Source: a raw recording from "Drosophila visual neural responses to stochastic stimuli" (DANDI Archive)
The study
The authors alter ion channel expression in single cell types of the fly's motion-detection circuit and ask how the timing of excitatory and inhibitory inputs to the direction-selective T4 and T5 cells relates to their speed tuning. T4 (light edges) receives excitation from Mi1 and Tm3 and inhibition from Mi4 and CT1.

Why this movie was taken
It is one of many recordings, across controls and manipulations, collected to measure visual responses of individual cell types; it was not chosen for what it shows. A living female Drosophila with RNAi against the potassium channel slowpoke in Tm3 is imaged in the optic lobe by two-photon microscopy (930 nm). Tm3 neurons carry GCaMP6f (brighter when calcium rises); the label says "Axons". One grey fluorescence panel, 195 frames, 0 to 59.69 s, about 0.31 s apart, each averaging 4 raw frames (1449-2228 of 11577), so faster changes are blurred. Times assume 13 Hz; a series header says 3 Hz, taken as an error. Visual stimuli were used in the session, but what was shown during this clip is not stored. Stripes or uniform flicker are probably stray stimulus light. Frames appear already motion-corrected (possible black margins and jumps), with 1 px smoothing, fixed contrast, and possible rotation or mirroring. Scale not recorded.

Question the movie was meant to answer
How does calcium in Tm3 neurons with slowpoke RNAi vary over time and between places during a visual-stimulus session?

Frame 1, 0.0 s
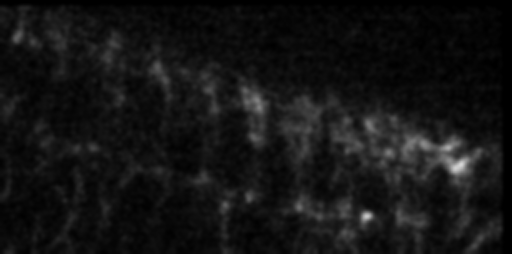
Tm3 neurons carry the light-ON signal through the fly's optic lobe, and here they report calcium through GCaMP6f. Each neuron runs along a retinotopic column, so neighbouring arbors look at neighbouring points in visual space. From other work, lamina L1 cells, which are inhibited by light, release less glutamate onto Tm3 when brightness rises. Tm3 then depolarises, calcium enters its terminals, and acetylcholine excites T4 dendrites in the deepest medulla layer, where its timing relative to Mi4 and CT1 inhibition shapes speed tuning.

Slowpoke is a calcium-activated potassium channel that normally helps repolarise the membrane. Knocking it down may prolong or reshape Tm3 depolarisation; this clip alone, without a control, cannot show that.

The arbors form repeated clumps in a dense band along the neuropil edge, joined by fine neurites to a thinner, patchy second layer, with more neurites beyond. This fits layered Tm3 branches, probably in the medulla, though the frame does not identify the strata. Most arbors are dim, consistent with low calcium, while those at one end of the band and one bouton-like spot in the second layer are brighter. A single frame cannot separate higher calcium there from more sensor or more membrane in focus.

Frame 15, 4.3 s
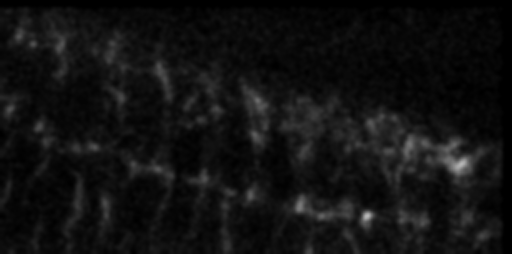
Calcium in the Tm3 arbors probably falls and then starts to rise again in many columns at once, as expected if they share a change in brightness. The outer band and second layer are already dimming as the clip opens, lose about 40% of their signal by 1.5 s and stay low until 3.7 s. By 4.0 s both layers have gained roughly half again in one sampled step, and at 4.3 s they are still near or below their starting level, so the rise may be incomplete. The tissue outside the neuropil brightens only about a tenth as much, so added stray light explains little of it. The fall would fit calcium clearance plus GCaMP6f decay, and the quick rise would fit calcium entry after L1 releases its inhibition, but the stimulus is unknown.

Movement in depth also contributes at 4.3 s. Thin neurites look sharper and different ones appear below the second layer, while an oblique one at the bright end of the band is lost. One spot in the outer band had held more of its signal than its neighbours during the low, but at 4.3 s it dims and blends into them while they stay brighter.

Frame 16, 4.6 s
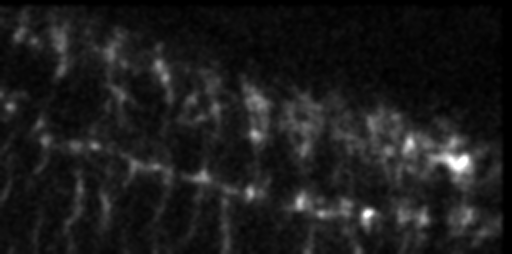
Calcium in the Tm3 arbors probably climbs steeply now, with the signal nearly doubling across columns and both layers in one sampled step. The arbor at the already bright end of the outer band gains most in absolute terms, reaching the display ceiling along with a short process leading into it, so its true peak is hidden. The rest of the outer band also gains by half to nearly double, and most second-layer swellings at least double, so the rise is widespread rather than confined to a few sites. The tissue outside brightens only slightly. A shared brightness increase relieving L1 inhibition could drive this. Since GCaMP6f usually rises within a few hundred milliseconds, the second step up could mean continuing calcium entry, or that the 4.3 s average caught only part of the rise.

Movement still contributes: the arbors look crisper, the nearby spot changes from elongated to compact, and the forked neurites beneath it fade. Sharper focus alone can raise small peaks, so local differences in gain cannot be read purely as calcium, or attributed to slowpoke loss.

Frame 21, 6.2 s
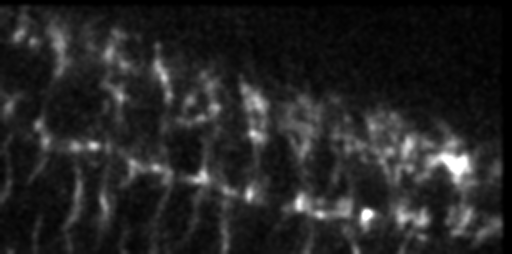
Calcium in the Tm3 arbors most likely pauses and then climbs a second step, shared across columns and both layers. From 4.6 to 5.5 s the arbors hold a plateau, sagging by only about 5%, which is too little to count as a separate fall. At 5.8 s they gain more than a third in one sampled step, and by 6.2 s both layers and the neurites beyond stand roughly 40% above their 4.6 s level. The arbor at the bright end of the outer band stays at the display ceiling, so its own peak is hidden.

Calcium is a stronger explanation this time, because most of the same neurites and arbors stay recognisable, although small depth shifts still sharpen some of them. The tissue outside the neuropil darkens at 5.2 s and brightens again through 6.2 s. If that is stray display light, a brightness increase relieving L1 inhibition could drive the second step, which adds to calcium still present from the first. The stimulus itself is not recorded, so this link is only probable.

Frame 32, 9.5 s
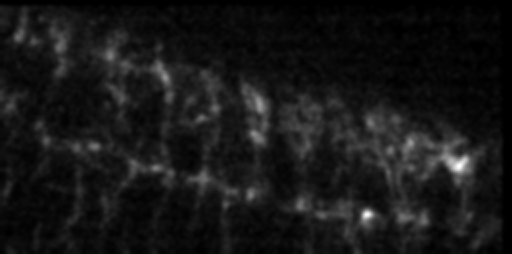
Calcium in the Tm3 arbors most likely stays near its peak until about 7.4 s, with brief fluctuations, sags by about a fifth to 9.2 s and then falls sharply across columns and both layers. In the step to 9.5 s the arbors lose about a quarter of their signal, the bright-end arbor shrinks back from the display ceiling, the second-layer swellings dim most, and the brightest bouton keeps only a small bright core. The gradual sag is slower than GCaMP6f decay usually is, so calcium entry probably tapers first, as expected if Tm3 adapts to its input, and then stops more abruptly. Slowpoke loss could prolong entry, but that needs a control.

The tissue outside the neuropil flickers from sample to sample during this high, then steadies, with faint stripes, by about 9.2 s. If that is stray display light, a flickering stimulus may have been driving Tm3 through L1, and its end may start the fall. The final drop is partly movement in depth: paired neurites linking the layers extend farther at 9.5 s, while many beyond the second layer fade.

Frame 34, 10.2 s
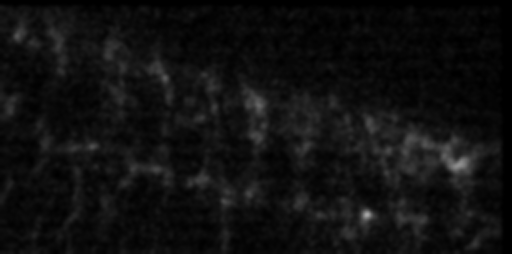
Calcium in the Tm3 arbors most likely keeps falling in every column and both layers, through two successive steps with no rebound. The signal drops by more than a quarter by 9.8 s and by about as much again by 10.2 s, as expected if calcium entry has largely stopped and clearance plus GCaMP6f decay, usually a few tenths of a second, now set the pace. A shared loss of excitation would do this across columns. The tissue outside the neuropil is no darker than before but no longer flickers, so if it carries stray display light, the display has probably stopped changing rather than gone dark.

The fall is slightly uneven. The bright-end arbor loses about 30% by 9.8 s, while the brightest bouton loses about a fifth and then catches up by 10.2 s. The bouton is already below the display ceiling at 9.5 s, so slower clearance or a different sensor load there is possible.

Many arbors keep their positions, favouring calcium as the main cause, but the paired neurites blur and fade, so movement in depth probably adds to the drop.

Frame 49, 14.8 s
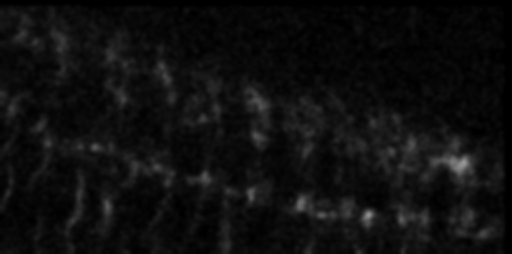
Calcium in the Tm3 arbors probably reaches a shared low and then begins to rise again across columns and both layers. The arbors keep dimming until about 11.5 s, stay low through 13.8 s, and by 14.2 s have gained roughly 60%. The bright-end arbor and brightest bouton remain faintly visible throughout, and the tissue outside does not brighten, which favours calcium over stray light. The first gain is strongest in the columns far from the bright end, so the drive may not reach all points of visual space equally.

The rise then pauses. From 14.2 to 14.8 s the average signal hardly changes: the bright-end arbor gains slightly while many far columns slip back. The outer-band spot and the thin branch beside the bright end lose nearly half their signal, and the V-shaped arbor becomes a compact bar, while second-layer swellings and deeper neurites look crisper. A depth shift best explains that mixture, so it does not establish a separate second-layer calcium response.

Stray light outside the neuropil stays steady through the low and first dips at 14.5 s. If it reports the display, the drive may be changing again just as calcium begins to rise.

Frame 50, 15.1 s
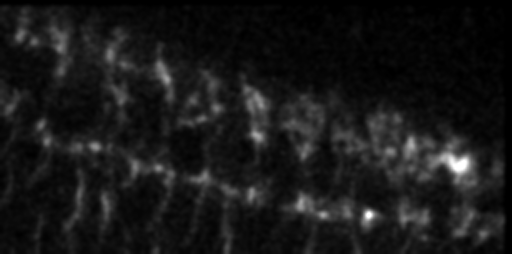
Calcium in the Tm3 arbors probably climbs steeply now, as the recovery that began around 14 s resumes after its pause. The signal more than doubles in nearly every column and both layers within one sampled step, and the bright-end arbor and brightest bouton both reach the display ceiling, hiding their peaks. The tissue outside does not brighten, which argues against stray light. A shared brightness increase relieving L1 inhibition could drive this, with GCaMP6f's lag carrying the rise.

The outer arbors, boutons, second-layer swellings and deeper neurites all rise by a similar factor, a little over two. Calcium therefore seems to rise throughout these Tm3 processes, or the sensor's signal spreads along them, and nothing here singles out synaptic swellings as the entry site.

Movement in depth also contributes: the bright-end arbor regains its curved V shape, the outer-band spot returns, and some deeper neurites sharpen while one at the opposite end fades. The outer band's return supports the earlier caution that its weakness at 14.8 s was partly a focus effect.

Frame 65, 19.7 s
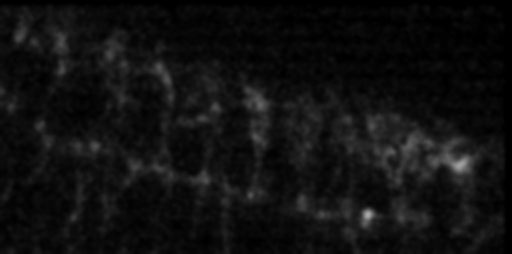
Calcium in the Tm3 arbors probably stays high for about 4 s, interrupted by modest fluctuations, makes one last brief rise at 18.8 s and then falls across columns and both layers. The second layer and deeper neurites dim first, by 19.1 s. Outer arbors that never reach the display ceiling lose less at that step, so clipping alone does not explain the difference. By 19.7 s all have dropped sharply.

In other studies Tm3 responds rather transiently to a light step, so a plateau this long would fit repeated brightness changes blurred by averaging. The tissue outside the neuropil supports that: it flickers strongly through the plateau, is darkest at 18.5 s just before the last rise, and then steadies with faint stripes as the fall begins. If it carries stray display light, a flickering stimulus drives the high and a steady display does not. Slowpoke loss prolonging calcium entry remains possible, but the plateau does not require it.

The bright-end arbor and the forked neurites beside it keep their shapes as they dim, so movement in depth explains less of this fall than of earlier ones.

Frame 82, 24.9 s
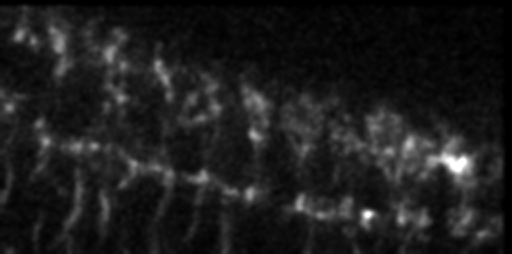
Tm3 calcium most likely sinks to a second long, shared low and then climbs steeply in every column and both layers. Arbors dim through 20.6 s, stay low from about 21.5 to 23.7 s, begin to recover between 24.0 and 24.3 s, and are strongly bright by 24.9 s. The bright-end arbor and brightest bouton are back at the display ceiling, while tissue outside the neuropil brightens only slightly, favouring calcium entry over stray light. The first gain is now larger near the bright end and in the middle columns than in the far columns.

The main rises, near 4, 14 and 24 s, are roughly 10 s apart, as are the falls near 9.5 and 19.7 s. A stimulus alternating about every 5 s could explain this. Light outside the neuropil is steady and striped through the low at about the same average level as in the highs, then starts to fluctuate near 24 s. If it is display light, the alternation is between a changing and a steady display rather than between light and dark, with L1 inhibition relieved at each brightening.

A thin zigzag branch visible during the low is outshone by the compact bright-end arbor at 24.9 s, and deeper neurites sharpen, so a depth shift may inflate part of the rise.

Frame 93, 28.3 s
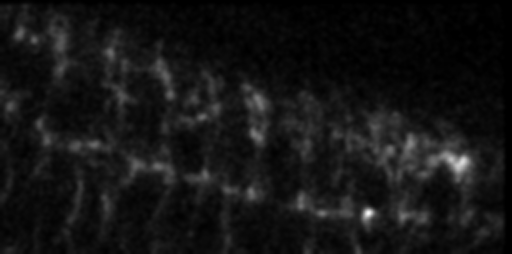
Tm3 calcium probably stays in its high phase but does not hold steady. Both layers dim together by 25.5 s, recover gradually to a second peak at 27.7 s, and dim again by 28.3 s without reaching the earlier shared low. The bright-end arbor and brightest bouton follow the same course, returning to the display ceiling at 27.7 s. A single light step followed by adaptation would not readily explain that second peak. Repeated brightness changes, acting through L1 across many columns, could, though a common change in excitation light or focus could also dim everything together.

The V-shaped arbor and most columns stay recognisable, so large depth shifts are unlikely. Near the bright end, however, the second layer recovers less than the outer arbor, perhaps from local calcium differences or slight defocus. The dimming at 28.3 s may begin the next fall, expected near 29.5 s if the 10 s pattern holds, but it is no larger than the earlier dip.

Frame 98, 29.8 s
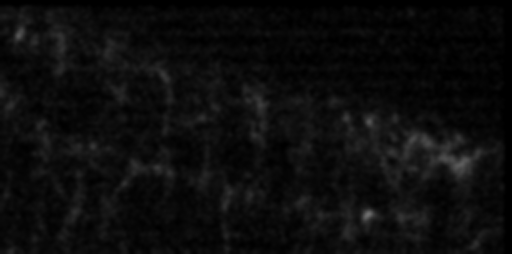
Tm3 calcium most likely starts its third shared fall here, after one last brief rise. Both layers brighten at 28.6 s, by more than a third on average, with the bright-end arbor and brightest bouton at the display ceiling, so the dimming at 28.3 s was a fluctuation, not the start of this fall. Arbors ease by 28.9 s, drop by a third at 29.2 s and keep fading through 29.8 s, as expected if calcium entry falls off and clearance plus GCaMP6f decay follow. Falls near 9.5, 19.7 and 29.2 s strengthen the 10 s pattern, making a repeating stimulus more likely.

The tissue outside the neuropil is dark at 28.3 s and among its brightest at 28.6 s, then settles to a steady, striped level from 29.2 s as the fall begins. If that is stray display light, a brightening relieving L1 inhibition could produce the last rise, and the end of flicker, rather than loss of light, could bring the fall.

Most columns stay recognisable, favouring calcium, but a thin arched branch emerges near the bright end. Dimmer neighbours may unmask it, or the tissue may shift slightly in depth.

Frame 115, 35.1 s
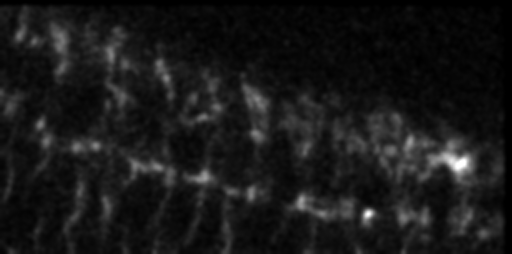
Tm3 calcium probably completes its third long low and climbs again across columns and both layers. Arbors keep fading to about 31.7 s, stay low through 33.8 s, recover slightly by 34.2 s and are far brighter by 35.1 s, with the bright-end arbor and brightest bouton at or near the display ceiling. Rises near 4, 14, 24 and 34 s strengthen the case for a repeating stimulus. The first gain is clearest in columns far from the bright end, as near 14 s, but near 24 s the bright end led. A fixed retinotopic delay is therefore unlikely, and local differences in the drive are more probable.

Faint stripes outside the neuropil persist through the low, at a steady level, and are gone by 34.2 s, when that light begins to fluctuate. Its average level hardly differs between lows and highs. If it is display light, the display is lit in both phases, and Tm3 is low while it is steady and high while it changes, which an ON cell that adapts to constant light would do.

The bright-end arbor changes from a thin zigzag to a compact bar, and second-layer swellings sharpen, so a recurring depth shift may add to each rise.

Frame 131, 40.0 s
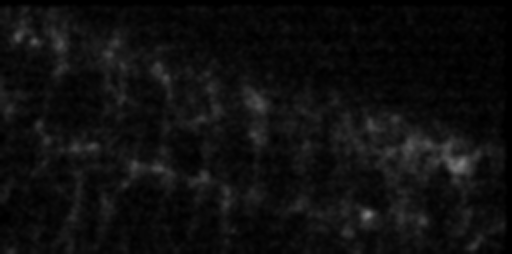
Tm3 calcium probably stays in its fourth high phase until about 39 s, then falls again across columns and both layers. The arbors are brightest around 35.7 s, dip by 36.3 s, return to a lower peak near 37 s, and sag to a level that holds from 37.5 to 38.8 s. At 39.1 s they rise briefly by more than a quarter, putting the bright-end arbor and brightest bouton back at the display ceiling. All are far dimmer by 40.0 s, which extends the roughly 10 s pattern of falls. The early dip resembles those near 5 and 25 s but is followed by a second, longer one, so the fluctuations within a high are less regular than the main rises and falls.

The tissue outside the neuropil turns dark from about 38.2 to 38.8 s and returns at 39.1 s to the steady, striped level of the lows. If that is display light, the step back up from dark could briefly excite Tm3 through L1, much like the last rises at 18.8 and 28.6 s, before a steady display leaves it to adapt. The main columns keep their positions, favouring calcium over a large movement, but some neurites blur at 40.0 s.

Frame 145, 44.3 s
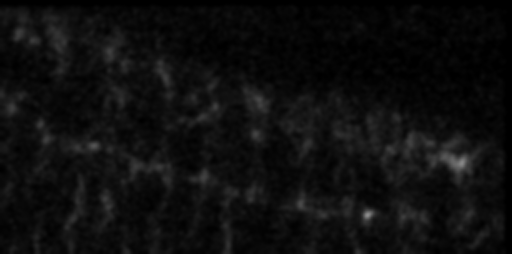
Tm3 calcium most likely completes a fourth long, shared low and begins a fifth rise. Arbors in both layers keep dimming to about 41.5 s and stay low, faintest around 43.7 to 44.0 s. By 44.3 s the signal has nearly doubled and most columns are clearly brighter, as expected if calcium entry resumes across them, with similar early gains at the two ends of the band. The bright-end arbor has regained only about a quarter of its usual range, so the climb is probably incomplete. Rises near 4, 14, 24, 34 and 44 s make a repeating external drive the best explanation.

Faint stripes outside the neuropil persist at a steady level during the low, then fade as that light dips at 44.0 s and starts to return at 44.3 s. If it is display light, the stimulus starts changing just as the arbors respond, and a brightening after a brief dimming would relieve L1 inhibition in the usual ON sense.

One outer-band spot stays visible through most of the low, then loses signal and blends into its neighbours as they brighten, as it did near 4 s. With the arbor's zigzag again becoming a compact bar, this suggests a recurring depth shift accompanying the calcium rise.

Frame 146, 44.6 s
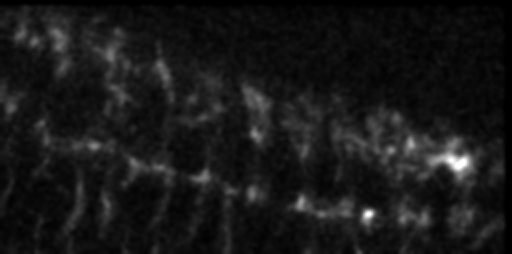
Tm3 calcium most likely continues its fifth rise to a peak here, with the average signal nearly doubling across almost every column and both layers within one sampled step. The bright-end arbor and brightest bouton reach the display ceiling again, hiding their true peaks. The 44.3 s average therefore probably caught only the start of the climb, and calcium entry plus GCaMP6f's lag carry it on. The tissue outside the neuropil also brightens, to one of its highest levels, but gains only about a sixth as much as the arbors, so added light explains a small part. If it is display light, a strong brightening coincides with the rise, as an ON response through L1 predicts.

The arbors mostly brighten in place: the bright-end arbor, the brightest bouton and the second-layer swellings keep their positions, which favours calcium over a large movement. The bright-end arbor and bouton gain more than twofold, the second layer about one and a half, which could reflect stronger calcium entry or better focus at those sites.

Focus probably still contributes, because deeper neurites sharpen with little change in overall signal, and small spots beside the bright-end arbor become distinct. The shared rise fits a common visual drive, but says nothing specific about slowpoke loss.

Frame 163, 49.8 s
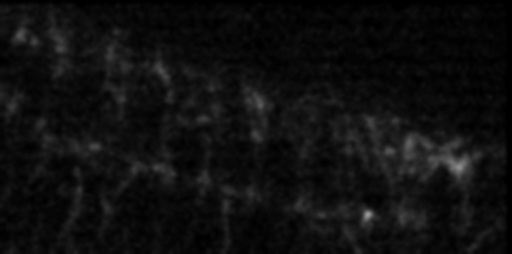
Tm3 calcium most likely completes its fifth high phase and then falls again in both layers. Across the columns, the arbors dim to a minimum near 46.2 s, recover sharply by 46.5 to 46.8 s with the bright-end arbor and brightest bouton at the display ceiling, and ease from 48.0 s. They rise briefly once more at 49.2 s, then drop, and by 49.8 s all are much dimmer, the bouton keeping only a small bright core. The fall fits the earlier ones, about 10 s apart.

The early dip comes about 1.5 s after the main rise, later than those near 5 and 25 s, and the later recovery is abrupt. Adaptation followed by renewed input is possible, but a fixed response is unlikely, and common changes in excitation light or focus remain possible.

The tissue outside the neuropil fluctuates during the high, and faint stripes return at a steady level from 48.9 s, just before the last rise. If they are display light, the stimulus stops changing then, as before earlier falls, and Tm3 may lose its drive without the display going dark. Thin branches around the bright-end arbor stand out at 49.8 s, perhaps unmasked by dimming or by a slight depth shift.

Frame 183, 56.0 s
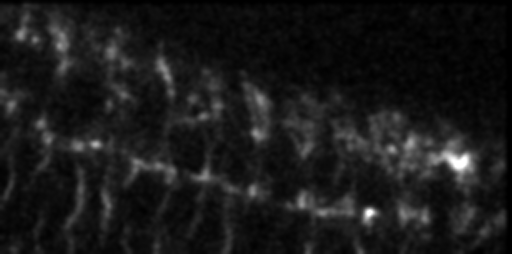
Tm3 calcium most likely passes through a fifth long, shared low and is high again in both layers, now in a sixth high phase. Arbors fade further by 50.8 s and stay low through 53.8 s, when the brightest bouton is only a faint spot. A small gain by 54.5 s, clearest in the columns far from the bright end, slips back at 54.8 s. At 55.1 s the bright-end arbor then climbs strongly while the far outer arbors hardly change, and by 56.0 s almost every column is bright, with that arbor and the bouton at the display ceiling. This stepwise rise fits the 10 s pattern. The changing order of places suggests that input differs locally at first, or that focus shifts, more than a fixed delay across columns.

Light outside the neuropil is steady in the low, dims at 54.5 to 54.8 s and returns at 55.1 s as the main climb begins. If it is display light, a brightening relieving L1 inhibition could drive that climb.

The outer-band spot again survives the low and then loses its distinctness, while the bright-end arbor's thin branches give way to a compact V and deeper neurites sharpen. A slight depth shift locked to the cycle therefore probably inflates the calcium rise.

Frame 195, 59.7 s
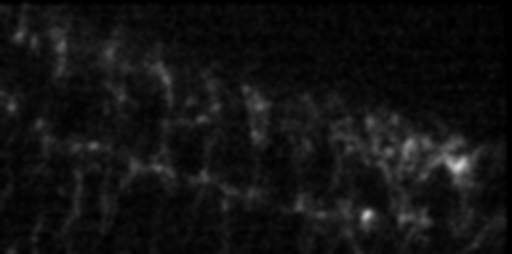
Tm3 calcium most likely stays high until about 57.8 s, dips, rebounds briefly and then starts a sixth shared fall. Both layers dim by 58.5 s, and the bright-end arbor and brightest bouton are back at the display ceiling by 59.1 s. By 59.7 s nearly all arbors have dimmed, in step with the earlier falls about 10 s apart, though the clip ends before a low can confirm it.

Similar late rises came at 18.8, 28.6, 39.1 and 49.2 s, each just before a fall, so this one at 59.1 s continues a pattern spaced about 10 s apart. Faint stripes outside the neuropil seem to return around or just after it. A brief L1-driven ON response as a changing display settles to a steady level could explain these rises, but common focus or excitation changes remain possible.

The forked neurites keep their place through the dip and rebound, favouring calcium, while longer thin branches at 59.7 s suggest unmasking or a slight depth shift. Overall, the columns mainly vary together on a 10 s cycle; without a matched comparison, slowpoke's contribution remains unknown.

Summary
Tm3 neurons relay brightness increases to T4. From other work, light inhibits L1, which reduces glutamate release onto Tm3; Tm3 then depolarises, with GABAergic inhibition also shaping the ON response [PMC6845231], calcium enters its terminals and acetylcholine is released. Here GCaMP6f reports that calcium in a dense outer band of arbors, a second layer of swellings and the neurites beyond.

Most columns and both layers varied together. The clip opens with calcium already falling; Tm3 calcium then probably rose near 4, 14, 24, 34, 44 and 54-55 s, stayed high for roughly 4 to 5 s with fluctuations, and fell from about 9.2, 18.8, 28.6, 39.1, 49.2 and 59.1 s. Lows followed the first five of these falls; the clip ends before the sixth could be confirmed. Average arbor signal was about 3.5 times higher in highs than in lows. Both levels declined over the minute, by about 30 to 40%, with a similar ratio, which fits bleaching or slow focus drift better than adaptation. The roughly 10 s cycle suggests a repeating visual stimulus. Light outside the neuropil flickered in the highs and was steady in the lows at a similar average level, so the alternation was probably between a changing and a steady display, though nothing stored confirms this.

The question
The movie answers this partly. Over time, Tm3 calcium alternates between shared highs (24.9 s) and lows or falls (10.2 and 59.7 s), with 44.3 s catching a rise beginning. Between places, neighbouring columns and both layers follow nearly the same course, but the far columns differ somewhat: they led the first gain near 14, 34 and 54 s, and the bright end led near 24 s, so a fixed delay is unlikely. Brightness also differs: the arbor at one end of the outer band and one second-layer bouton are brightest in most phases, including 0.0 s. Stronger calcium entry, more sensor or better focus could each explain that. A thin branch and a spot near the bright end changed less than twofold. Display clipping hides peaks, averaging blurs fast changes, and depth shifts confound local differences. One unmanipulated Tm3 fly in the same dataset shows a similar 10 s cycle with roughly 5 s highs and falls about as fast, so these features do not require slowpoke knockdown. With one control and no stimulus record, its effect cannot be judged, and absolute times depend on the assumed 13 Hz.

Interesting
1. Tm3 is high while light outside the neuropil flickers and low while it is steady and striped. If this is display light, these ON cells respond to repeated brightness changes and adapt to a constant display, which would fit the dataset's stochastic stimuli. Confidence that the two phases coincide is high; that the light reports the stimulus, moderate. Aligning raw frames to the stimulus log and a photodiode would test it.

2. Calcium makes a brief last rise just before each of the last five falls, at 18.8, 28.6, 39.1, 49.2 and 59.1 s. Several follow a dark moment outside the neuropil, so an ON response as the display returns to a steady level is possible. Dips also occur within the highs, at less regular times. Confidence that the late rises occur is moderate to high; the cause is uncertain. Unaveraged recordings with known steps, in knockdown and control flies, would test it.

3. Thin branches near the bright end are repeatedly outshone by a compact arbor as calcium rises. Masking explains much of this, because the branches brighten less rather than disappear. Yet they and a nearby spot briefly lose signal around some rises, as at 4.3 and 14.8 s, so a stimulus-locked brain movement is likely too. Confidence is moderate. A calcium-insensitive red marker with volumetric imaging would separate the two.

